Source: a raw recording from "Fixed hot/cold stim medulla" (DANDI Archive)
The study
The authors image calcium by two-photon microscopy in live larval zebrafish while the water flowing past them is warmed and cooled, to ask how medulla neurons represent hot and cold.

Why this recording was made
It is one of many. Optical planes were recorded one after another, each during its own run of the same roughly 18 min sequence, to sample neurons at different depths and in several fish. This is fish 76, 5 days old, nac -/-; Elavl3-H2B:GCaMP6s, plane index 2, aimed at the medulla (hindbrain); neighbouring regions may be included. H2B:GCaMP6s sits in neuronal nuclei: each small spot is a nucleus, brighter when its neuron is active. One grey panel, 0-1068 s, 171 frames, each a 6.3 s average; 0.893 µm pixels. Approximate temperatures: about 25 °C at start; cooling to 19 by 78 s; 25 at 103-136 s; 30 by 160 s; 28.6 at 194 s; 33.6 by 225 s; 31.8 at 318 s; cooling to 18.6 by 417 s, held to 497 s; 25 at 543-626 s; 32 at 662-732 s; 25.8 at 807 s; 18.6 by 925 s, held to 970 s; 28 by 1006 s; 25.4 at 1052 s; 30 at the end. Averaging hides fast events; there is smoothing but no motion or bleaching correction. Contrast is fixed; orientation may be rotated or mirrored.

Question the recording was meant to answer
Does fluorescence of nuclei in this plane change with water temperature or its direction of change, and if so, where and when?

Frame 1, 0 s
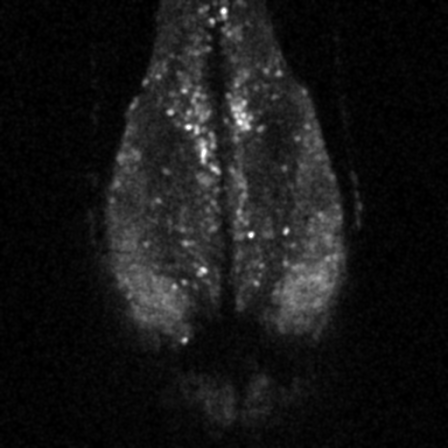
The hindbrain of a five-day-old zebrafish larva lies in this plane, probably tapering toward the spinal cord at its narrow end and widening rostrally, its halves separated by a dark midline seam. Most differentiated neurons carry the nuclear calcium sensor. Spots mark individual nuclei, while darker zones between them are probably fibre-rich neuropil, where axons and dendrites hold little of it. The depth is not stated. The narrow, closed seam, sparse bright nuclei and wide neuropil suggest a fairly ventral level; if so, the finely grained rostrolateral masses are packed small hindbrain neurons rather than the cerebellar granule cells they resemble. I call them putative granule-cell masses only as a label. The faint paired tissue beyond them lies rostral to the hindbrain and is unidentified.

In zebrafish, skin temperature reaches the hindbrain largely through trigeminal and spinal sensory neurons. Other studies found hindbrain neurons that follow heat level, its rate of change, or cooling, and that help shape swimming. Repeated warming and cooling will test whether cells here track absolute temperature, direction of change, or neither.

The fish starts near 25 °C, just before the first cooling. GCaMP6s is already strong in paramedian clusters on both sides of the caudal hindbrain and in a few isolated rostral nuclei, against a dim majority. These cells may be tonically active, or they may simply express more sensor; one averaged frame cannot separate these, nor assign any cell a thermal response. This is the baseline for comparison.

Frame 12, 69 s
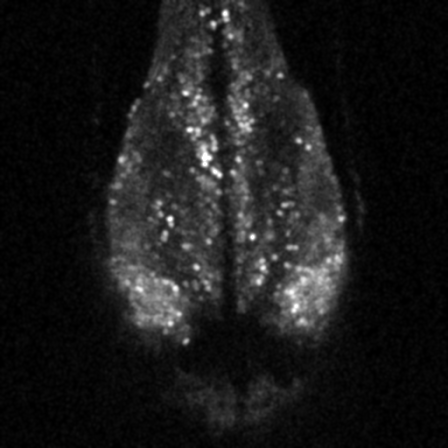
As the water cools toward 19 °C, neurons become active on both sides of the hindbrain. Nuclear GCaMP6s changes little until about 44 s, then rises by 57 s and further by 69 s in scattered nuclei between midline and lateral edge, in rostromedial groups and across the putative cerebellar granule-cell masses. Cold-driven sensory input is a plausible cause, perhaps reaching granule cells through mossy fibres, but arousal or attempted swimming could recruit them too. The lag may reflect a threshold, or the slow rise of nuclear calcium and GCaMP6s.

Responses differ between cells: one bright isolated nucleus beside the rostral hindbrain fades as its neighbours brighten, while the caudal paramedian clusters stay bright, with some gain on one side. This patchiness argues against a uniform temperature effect on the sensor, though a slight tissue shift could swap some nuclei in or out of focus. Cold level and falling temperature still coincide; the coming rewarming may separate them.

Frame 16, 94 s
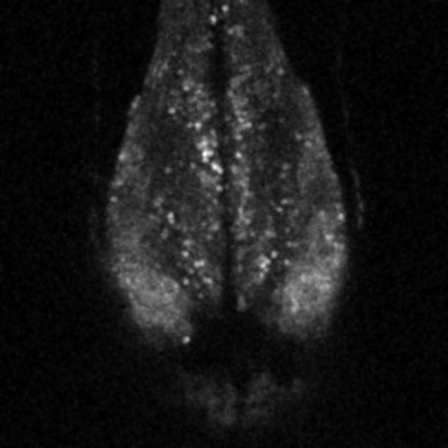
Neurons on both sides of the hindbrain reduce their activity as the water turns from cooling to rewarming, so the cold-associated response is ending. GCaMP6s stays high or still rises in some cells through 75-82 s, around the coldest point; it then weakens by 88 s and more widely by 94 s. The putative granule-cell masses lose most of their bright nuclei, leaving a more even glow, and the caudal paramedian groups and mid-lateral clusters fade too.

The water is probably still below 25 °C, so this fits drive from falling temperature, which stops at the turn, or a cold threshold now crossed. Slow nuclear calcium and sensor decay would stretch the decline over several frames. Cells differ: one near-midline nucleus already dims by 75 s while its neighbours persist, and one paramedian cluster stays comparatively bright. Nuclei and tissue texture also shift by 94 s, so a focus change may account for part of the loss and for some newly distinct rostromedial nuclei.

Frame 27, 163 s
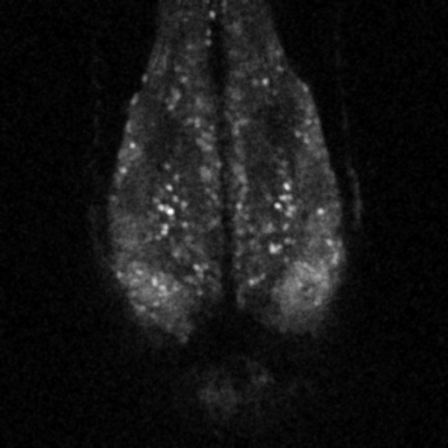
Warming toward 30 °C quiets caudal paramedian hindbrain neurons and excites groups midway between midline and lateral edge. At the 25 °C hold, the groups lit in the cold stay mostly quiet, while paramedian cells regain activity on both sides by 138 s. One rostromedial nucleus also brightens by 119 s and is brighter at 132 s without any temperature step; tissue texture had shifted after rewarming, so it may be spontaneous activity or a cell brought into focus.

By 151 s, as the water warms, the paramedian clusters dim sharply, and the mid-lateral groups brighten on both sides. These are strongest at 157 s and prominent at 163 s, when scattered nuclei in one putative granule-cell mass also brighten. Several mid-lateral nuclei sit exactly where nuclei lit at 69-82 s in the cold, so the same cells seem to respond to both departures from 25 °C and not to heat alone.

This bilateral pattern fits converging warm and cold input, or arousal and swimming provoked by either, with the paramedian cells inhibited or losing drive; their dimming makes high sensor expression alone a weaker explanation. A texture shift at 151 s hints at some focus change. Heat level and rising temperature still coincide.

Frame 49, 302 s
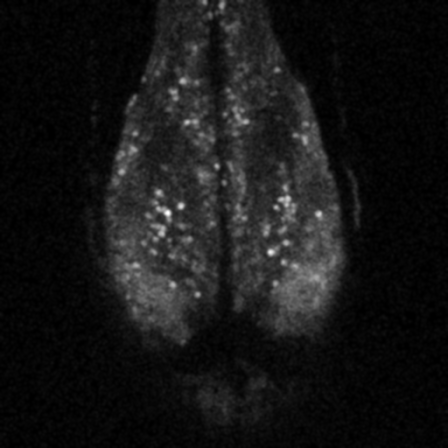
Heat keeps the mid-lateral hindbrain groups active. Their nuclear GCaMP6s weakens as the water slips toward 28.6 °C, reaches a trough near 201 s just after rewarming starts, recovers by 207-214 s, and is strong on both sides at 232 s, near the 33.6 °C peak. The signal then fluctuates without a clear decline to 302 s while the water cools slowly but remains hot. Sustained input from heat-sensitive pathways is plausible; slow nuclear calcium decay alone is unlikely to hold them up over a minute. Persistent arousal could, and some of these cells also lit in the first cold, so they may not report heat specifically.

Caudal paramedian neurons behave differently. They are subdued at 214-232 s, then recover modestly on both sides from about 245 s despite the heat, staying well below their level at the earlier 25 °C hold. That fits suppression by heat or rising temperature that partly adapts.

Lateral-edge nuclei brighten repeatedly between about 214 and 290 s instead of once. Their short peaks may be intermittent activity, or tissue shifts that bring them into focus. Putative granule cells also light up again in scattered, brief episodes at 220-251 s before quieting.

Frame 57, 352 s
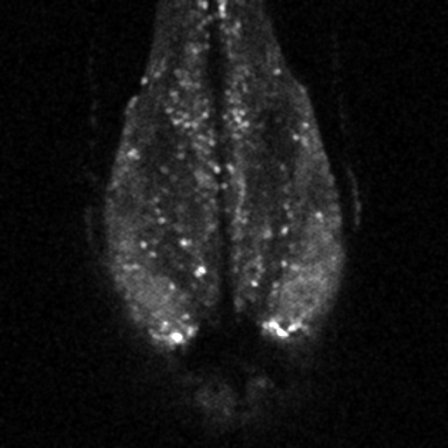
Fast cooling after sustained heat coincides with explosive activity in a new population: neurons at the rostromedial tips of both putative granule-cell masses are quiet at 320 s, active by 327 s and close to the sensor's display limit from 333 to 352 s. The water has only just begun to fall from about 32 °C and is still near 27 °C at the end, so cold level cannot explain the onset. Falling temperature is one candidate. The near-simultaneous, very intense onset on both sides could equally be a local, seizure-like discharge in tissue made excitable by heat; in a neighbouring plane of this fish the same tips fire at the same moment, and in another most of the hindbrain lights up within about 12 s. Tissue shifts around 320-327 s, but the tips stay bright after the 302 s nuclear pattern largely returns, making a focus change an unlikely cause.

Mid-lateral groups keep firing through cooling onset, then lose most nuclear GCaMP6s between 333 and 346 s, as expected if heat input drops below threshold or is suppressed by rapid cooling; slow calcium decay would delay the dimming. Lateral-edge cells fade too. Caudal paramedian neurons strengthen, mainly on one side, and a few rostromedial nuclei, mostly on one side, become very bright.

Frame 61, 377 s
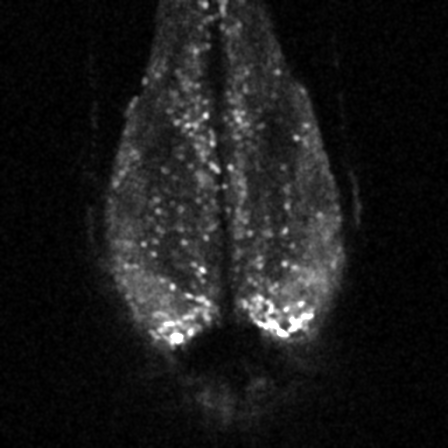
Intense activity spreads outward from the two rostral tips as cooling continues. The tip cells stay saturated while successive neighbours join: cells beside each core by 346-352 s, the medial groups between about 358 and 371 s, and by 377 s dense active bands reach toward the midline on both sides. The nuclei light up in place, but their onset times increase with distance from each core, at an average of very roughly 0.5 µm/s. Such an ordered front suggests local recruitment from neighbour to neighbour, as in a slowly spreading hyperexcitable discharge, though graded cooling thresholds arranged along the tissue could mimic it. Their identity remains unproven.

The water is only near 24 °C, close to the baseline at which this region was mostly quiet, so absolute cold is not needed. Falling temperature, contrast with recent heat, and self-sustaining activity all remain possible.

Other neurons diverge: the very bright rostromedial nuclei on one side weaken from about 364 s, suggesting an onset-type response, while small scattered nuclei farther caudally become clearer by 371-377 s. Slight focus changes may contribute to both. Caudal paramedian cells stay active without a clear further rise, and mid-lateral heat-associated groups remain mostly quiet.

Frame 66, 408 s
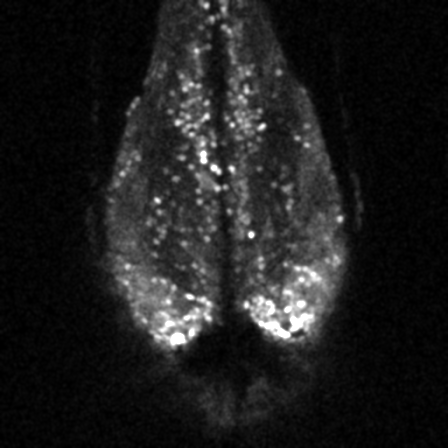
Cooling, from about 24 to 20 °C, draws still more neurons into the rostral activity while the early tip cells stay saturated. Within the putative granule-cell masses, activity extends caudolaterally: on one side an arc of nuclei appears by 390 s and strengthens through 408 s, while the opposite mass gains scattered bright nuclei more weakly, mainly from 396 s. These masses also lit up late in the first cooling, when no front crossed them, so a cold threshold or accumulated cold input is plausible; continued spread from the tips may add to it on this occasion.

Caudal paramedian neurons now rise further on both sides. A few near-midline cells just rostral to them brighten from 383-390 s, and one isolated nucleus farther rostrally brightens by 396 s and stays bright. It was also active at the start and in the first cooling. Some mid-lateral nuclei come back on by 390-408 s, more clearly on one side, again including cells that were active in the heat. These cells therefore do not simply encode warmth. Some rostromedial nuclei fade, consistent with transient responses, though slight focus change may contribute. Arousal remains possible; the coming cold hold should help separate cold level from falling temperature.

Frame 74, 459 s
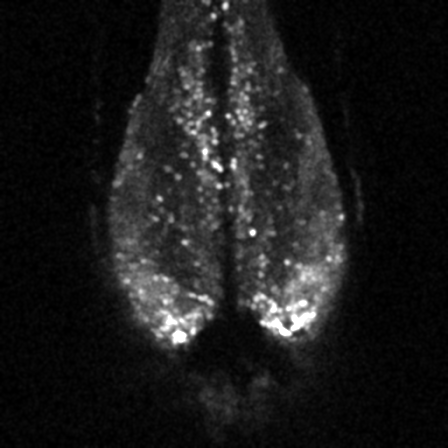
With the water now held near 18.6 °C, hindbrain neurons separate into sustained and fading responses. The rostral tip cells keep intense nuclear GCaMP6s at 459 s, about 40 s into the hold. Falling temperature alone therefore no longer explains them well: they may follow cold level, adapt slowly, or keep themselves active after the discharge that began at 327 s. Saturated signal and slow nuclear calcium decay could also hide a decline.

The caudolateral arc in one putative granule-cell mass loses contrast from about 427-434 s to roughly half of its rise, then holds that level to 459 s, while the opposite mass barely changes. This partial fading fits adaptation after cold recruitment, with some drive persisting in the cold. The medial tip groups weaken modestly on both sides by 452-459 s. Caudal paramedian cells dim only slightly and stay active, as do near-midline cells and the isolated rostral nucleus. Mid-lateral nuclei on one side remain moderately active to about 452 s and then weaken. Nuclear texture shifts a little by 452-459 s, so slight focus change may exaggerate the fading there.

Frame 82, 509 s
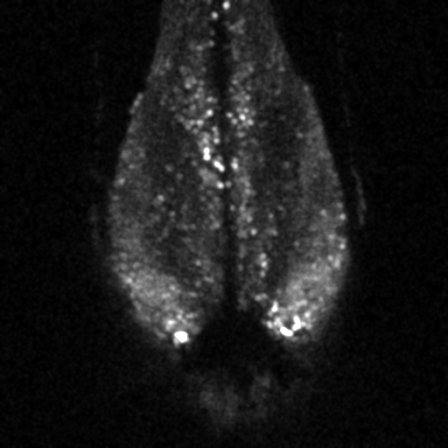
The rostral hindbrain activity winds down mostly before the water rewarms, so it does not simply follow cold level. Its medial groups shrink on both sides during the hold, somewhat faster on one, and are low by 509 s. The most rostral core cells stay intense even at 509 s, though fewer do once rewarming has begun at about 497 s. Adaptation to steady cold would produce this, and so would a self-limiting discharge whose late recruits recover first and whose starting cells recover last; saturation and slow nuclear calcium decay mask how early the cores begin to fall. The isolated rostral nucleus also weakens from about 477 s and is clearly dimmer by 490 s, still in the cold.

Other cells take different courses. A short rostromedial column on one side is bright from about 471-477 s with no temperature step and persists, perhaps reflecting delayed or non-thermal input. Near-midline cells remain active, while the caudal paramedian groups dim modestly by 503-509 s. Slight focus changes around 477 s and 503-509 s may exaggerate some losses. The mid-lateral nuclei that were active in deep cold fade toward baseline by 509 s.

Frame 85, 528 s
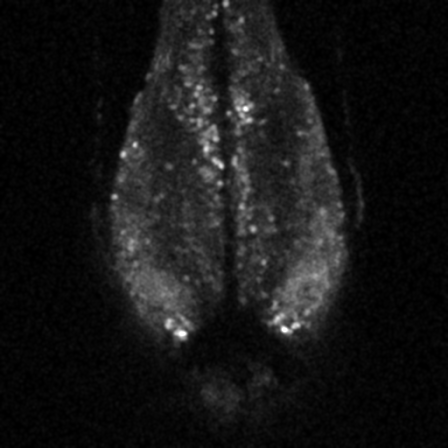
Rewarming, to about 23 °C by now, accompanies the end of the long-lasting rostral activity. The rostral tip cells lose nuclear GCaMP6s steadily on both sides from 509 to 528 s, leaving only a few bright cores, and the near-midline neurons rostral to the paramedian groups weaken too. Loss of cold-driven input, on top of the decline already under way, is likely; slow nuclear calcium decay would make it gradual. The one-sided rostromedial column persists to 521 s, then fades by 528 s, when a texture shift suggests some focus change.

A few lateral-edge nuclei, mainly on one side, become distinct at 521-528 s. The water is still cool, so this is not a heat response; it may be spontaneous activity or cells carried into focus as the tissue shifts. Mid-lateral heat-associated groups stay quiet, consistent with needing a larger departure from 25 °C.

Caudal paramedian neurons remain active but weaker: both groups fall by roughly a tenth to a fifth from their cold-hold level, although one cluster sharpens by 528 s. Slow rewarming thus reduces them only gradually so far.

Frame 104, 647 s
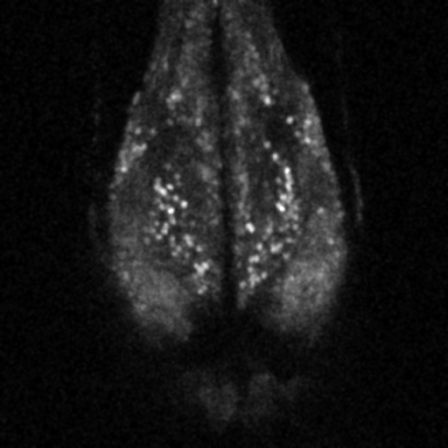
Warming above 25 °C again recruits heat-associated neurons and quiets the caudal paramedian cells. During the 25 °C hold the mid-lateral groups stay mostly silent to 628 s. By 647 s, with the water near 29 °C, they are strongly active on both sides in bands curving rostrally toward the midline, and lateral-edge cells brighten too. Rewarming from cold to 25 °C did not recruit the mid-lateral groups, so rising temperature alone is insufficient: they probably need a sufficient departure from 25 °C, or a rise within the warm range.

The paramedian cells dim twice. They fall on both sides by 553-565 s, as the slow rewarming to 25 °C finishes, to about the level reached after the first fast rewarming; they partly recover during the hold and drop again by 641-647 s. Loss of cooling or cold drive, or warm-linked inhibition with later adaptation, would fit. A focus shift near 540-547 s also brings lateral-edge nuclei briefly into view and may distort part of the first drop. Texture shifts strongly at 647 s, so focus probably exaggerates the bands, and arousal remains possible.

The rostral tip cells weaken further by 547 s and are silent by 565 s. A few isolated nuclei, including one rostromedial cell, brighten around the 25 °C hold, from spontaneous activity or focus.

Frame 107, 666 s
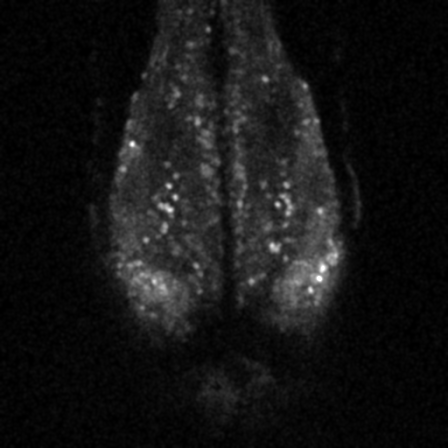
As the water reaches about 32 °C, a core of mid-lateral neurons stays active on both sides of the hindbrain while putative granule cells join in. The core nuclei keep strong GCaMP6s through 666 s, fading only modestly, which fits sustained heat input with some adaptation. The bands curving toward the midline mostly vanish by 653 s. That is too abrupt for nuclear calcium and sensor decay alone and coincides with another texture shift, so the 647 s note probably overstated their recruitment: many of those nuclei may have moved briefly into focus. Lateral-edge groups fade too, though one nucleus brightens by 660 s.

Scattered nuclei light up in one granule-cell mass from 653 s, and a lateral row in the other becomes intense by 666 s. Similar activity accompanied the first warming, so warm-driven mossy-fibre input is plausible, though arousal or swimming could recruit these cells. Caudal paramedian groups stay dim after the shift, supporting real suppression.

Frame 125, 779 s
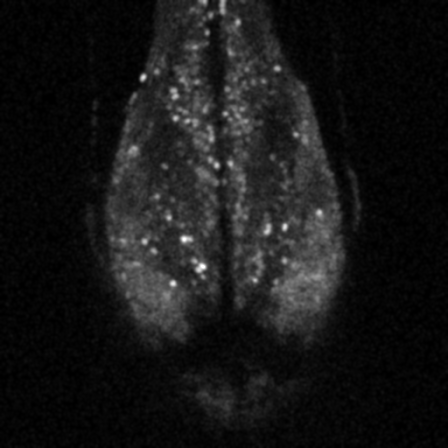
Steady heat at about 32 °C keeps the mid-lateral hindbrain groups active, and cooling then dismantles their response. Their nuclear GCaMP6s fluctuates through 741 s on both sides without a clear build-up or decline, weakens from 748-754 s, and mostly goes dark by 779 s, near 28 °C. Sustained heat drive fits, without needing slow integration or strong adaptation; the brief peaks at 679 and 722 s may be bouts of activity or small focus shifts. Lateral-edge cells flicker in a similar way. The intense putative granule-cell row, by contrast, is gone by 704 s, with only scattered brief activity afterwards, suggesting a transient warming or arousal response.

Caudal paramedian neurons stay subdued in the hold, creeping up a little by 716-729 s, and recover more with cooling, from about 735-741 s on one side and on both by 760-779 s. Release from heat-linked inhibition or drive from falling temperature is likely. Rostromedial and near-midline nuclei brighten too, the rostromedial ones strongly on one side by 767-779 s, as in the earlier cooling. Yet the rostral tip cells remain silent in this plane although the water again falls from 32 °C, at about 0.08 °C/s against 0.13 °C/s before, so cooling from heat does not reliably trigger them.

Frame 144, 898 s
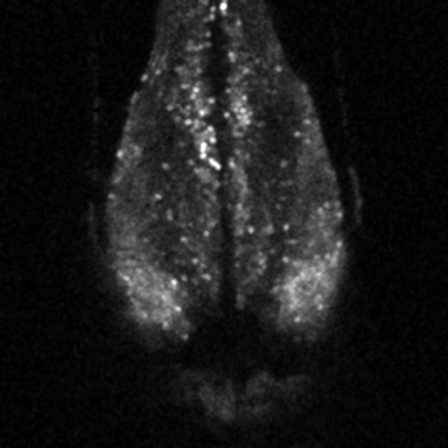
The last cooling proceeds in two steps and recruits hindbrain neurons in sequence, without the explosive early tip activity. A chain of near-midline cells just rostral to one caudal paramedian group gains nuclear GCaMP6s from about 804-817 s, when the water has reached 25-26 °C and is almost steady, is strong by 861 s and brightest at 898 s. The paramedian groups strengthen on both sides too. Because this build-up continues through nearly a minute of little temperature change, release from heat or slow integration explains it better than cooling rate; the one-sided chain could reflect a tilted plane rather than true asymmetry.

The putative granule-cell masses change little until about 867-873 s, when faster cooling resumes, then brighten on both sides by 880-898 s, as the water falls from about 23 to 21 °C. They also responded late in both earlier coolings, so recruitment at a cold threshold gains support. Arousal remains possible.

Rostromedial nuclei on one side fade by 817 s, again an onset-like response. Only a few nuclei near one rostral tip brighten by 898 s. Mid-lateral groups stay mostly quiet.

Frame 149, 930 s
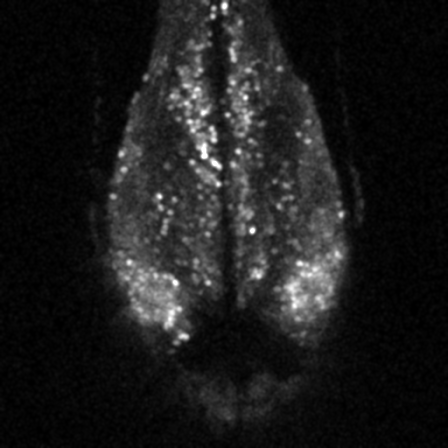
The last degrees of cooling, from about 21 °C to the 18.6 °C hold reached near 925 s, recruit additional late-responding neurons. In both putative granule-cell masses, GCaMP6s resolves into more bright nuclei from about 911 s, most strongly in one mass by 930 s. This third late response fits a cold threshold or accumulated cooling input. Caudal paramedian activity also spreads to more nuclei on both sides, while the near-midline chain stays intense.

At one rostral tip, a small cluster brightens by 924 s and strongly by 930 s; the opposite tip gains little. These cells therefore can respond near the cold extreme, without recent heat, when the water cools at about 0.10 °C/s. My suggestion that tip cells need faster cooling was too strict; the contrast with their explosive activity at 327-352 s may instead reflect a heat-primed discharge on that occasion.

Between midline and lateral edge, a short column of nuclei appears on one side from 905-911 s, with weaker counterparts opposite, and an isolated near-midline nucleus intensifies. Several column nuclei occupy the positions of cells that were active in heat, while others were not, so this region mixes cold-responsive cells with cells that respond at both extremes. Slight focus change or arousal could contribute.

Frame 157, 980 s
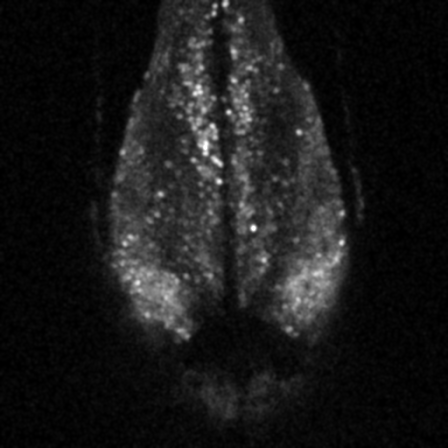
The rostral tip neurons keep building activity after the water stops cooling. One tip's cluster gains nuclear GCaMP6s to a peak around 936-955 s, its brightest cells matching their earlier intensity but in smaller number, and a small cell group at the opposite tip lights up to a peak at 955-961 s, so the response is bilateral but staggered. A rise at steady 18.6 °C fits cold level or slow integration better than falling temperature alone, though sensor lag could contribute. Both tips then begin to fade by 961-968 s, before rewarming starts near 970 s, so adaptation or spontaneous termination comes first and loss of cold drive can only add to it. No front spreads from them this time.

The putative granule-cell masses lose distinct bright nuclei gradually during the hold, leaving mostly diffuse glow by 974-980 s, which again suggests adaptation after cold recruitment. The column between midline and lateral edge holds through the early cold, weakens from about 961-968 s and is faint by 980 s, so it was active in the cold even though some of its cells also respond to heat. The near-midline chain stays active, the isolated near-midline nucleus remains bright, and the caudal paramedian groups dim modestly.

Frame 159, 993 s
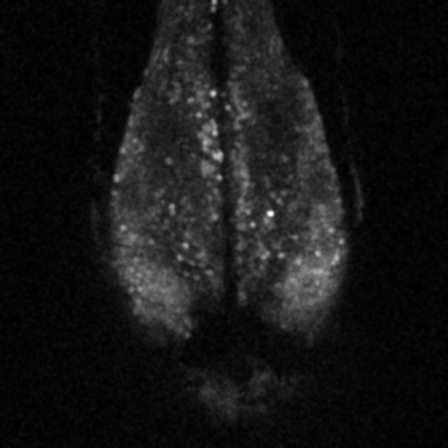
Fast rewarming, from about 19 to 24 °C, shuts down much of the cold-associated activity. Caudal paramedian neurons lose nuclear GCaMP6s on both sides by 986 s and are largely dim by 993 s. The near-midline chain weakens but keeps some active cells, the putative granule-cell masses lose more distinct nuclei, and the rostral tips are nearly quiet.

The paramedian cells also faded in the quick first rewarming and, more slowly, in the gentler one after 497 s, where they reached a similar low by 553-565 s. Loss of cold or cooling drive, or warming-linked inhibition, therefore recurs whenever the fish is rewarmed, and warming rate may set how soon they dim. This revises my 779 s emphasis on heat-linked inhibition: heat is not required. Dimming begins before the clear texture shift at 993 s, though focus probably exaggerates its end.

A few rostromedial nuclei on one side brighten at 986 s and some persist, perhaps responding to warming or arousal. The brightest isolated nucleus at 993 s is probably a different cell, possibly brought into focus. Mid-lateral groups remain quiet, consistent with the water being near 25 °C.

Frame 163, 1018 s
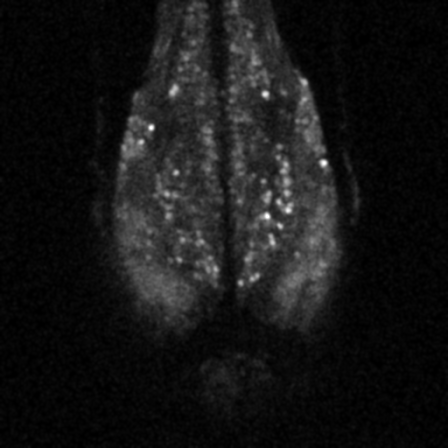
Rapid warming to about 28.5 °C first finishes quieting the cold-associated neurons, and only afterward do heat-associated cells appear. Through 1011 s the near-midline chain and caudal paramedian groups stay low or lose nuclear GCaMP6s, while mid-lateral groups stay mostly silent despite the fast rise, so warming rate alone does not drive them. By 1018 s, with the water held near 28.5 °C, these groups are bright on both sides, more strongly on one, with bands curving rostrally toward the midline, and lateral-edge nuclei stand out too.

Crossing a warm threshold near 28 °C, with lag from integration and slow nuclear calcium, is plausible. But nuclei across the plane change in a single frame: new caudal cells become distinct, and one rostromedial nucleus, bright from 999 to 1011 s, vanishes. The tissue is more displaced here than at any other time in the recording so far, so this section is not quite the same set of cells as before, and much of the onset is probably a focus shift, perhaps from a movement triggered by warmth. Whether these cells stay bright while the water stays warm will help separate the two.

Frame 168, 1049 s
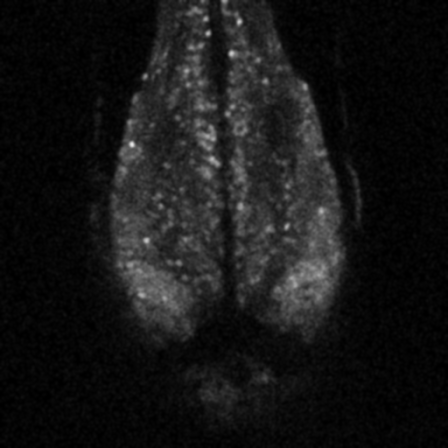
The brief heat response ends around the time the water starts to cool again. The mid-lateral core stays active on both sides at 1024 s, at the end of the 28.5 °C hold, so its recruitment is probably real, whereas the bands curving toward the midline have largely gone, supporting a focus effect there. The core then dims sharply by 1030 s, with the water still near 27.7 °C. One side keeps a weak row of nuclei that fades further by 1049 s. This fits a warm threshold near 28 °C, though the drop looks too quick for nuclear calcium and sensor decay alone, and the displaced tissue is sliding back at the same time, so focus probably adds to it. The cells lit at 1018 s, during the warm hold, with a lag of some seconds after the water had stopped warming.

Near-midline neurons on one side strengthen from 1037 to 1049 s, and caudal paramedian nuclei become more distinct on both sides. At about 25-26 °C, falling temperature or release from warm-driven inhibition explains this better than absolute cold, although the returning focal plane would also reveal them. A few putative granule cells brighten by 1049 s, when texture also shifts.

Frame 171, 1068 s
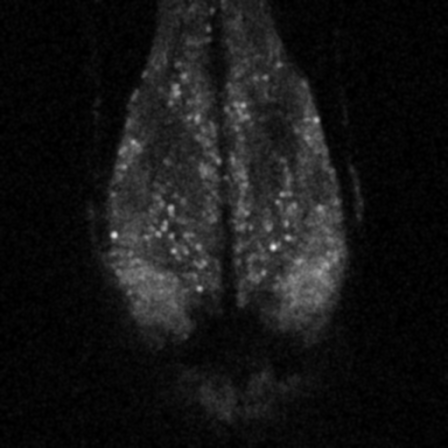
Warming from about 25 to 30 °C begins to recruit the heat-associated neurons a final time. Mid-lateral nuclei are quiet at 1055 s, gain GCaMP6s by 1062 s, more clearly on one side, and are brighter on both by 1068 s, still well below their levels in the long hot periods; the bands curving rostrally toward the midline gain a little as well. Some lateral-edge cells strengthen and one becomes intense. The caudal paramedian groups, still active at 1055 s, change unevenly: one rises at 1062 s, then both dim in the last frame, although a few cells near their rostral end stay bright. The near-midline cells weaken, and scattered granule-cell-mass activity at 1055 s fades to a diffuse glow.

Warm-driven excitation with suppression, or lost drive, of paramedian cells remains plausible. The bands probably hold real heat-responsive neurons lying mostly just off this plane: in a neighbouring plane of this fish they stay active throughout the hot periods, and here they appear when the tissue shifts with warming. The loss of one isolated rostral nucleus by 1062 s hints at such a shift. Arousal also remains possible, and the recording ends before the response can develop.

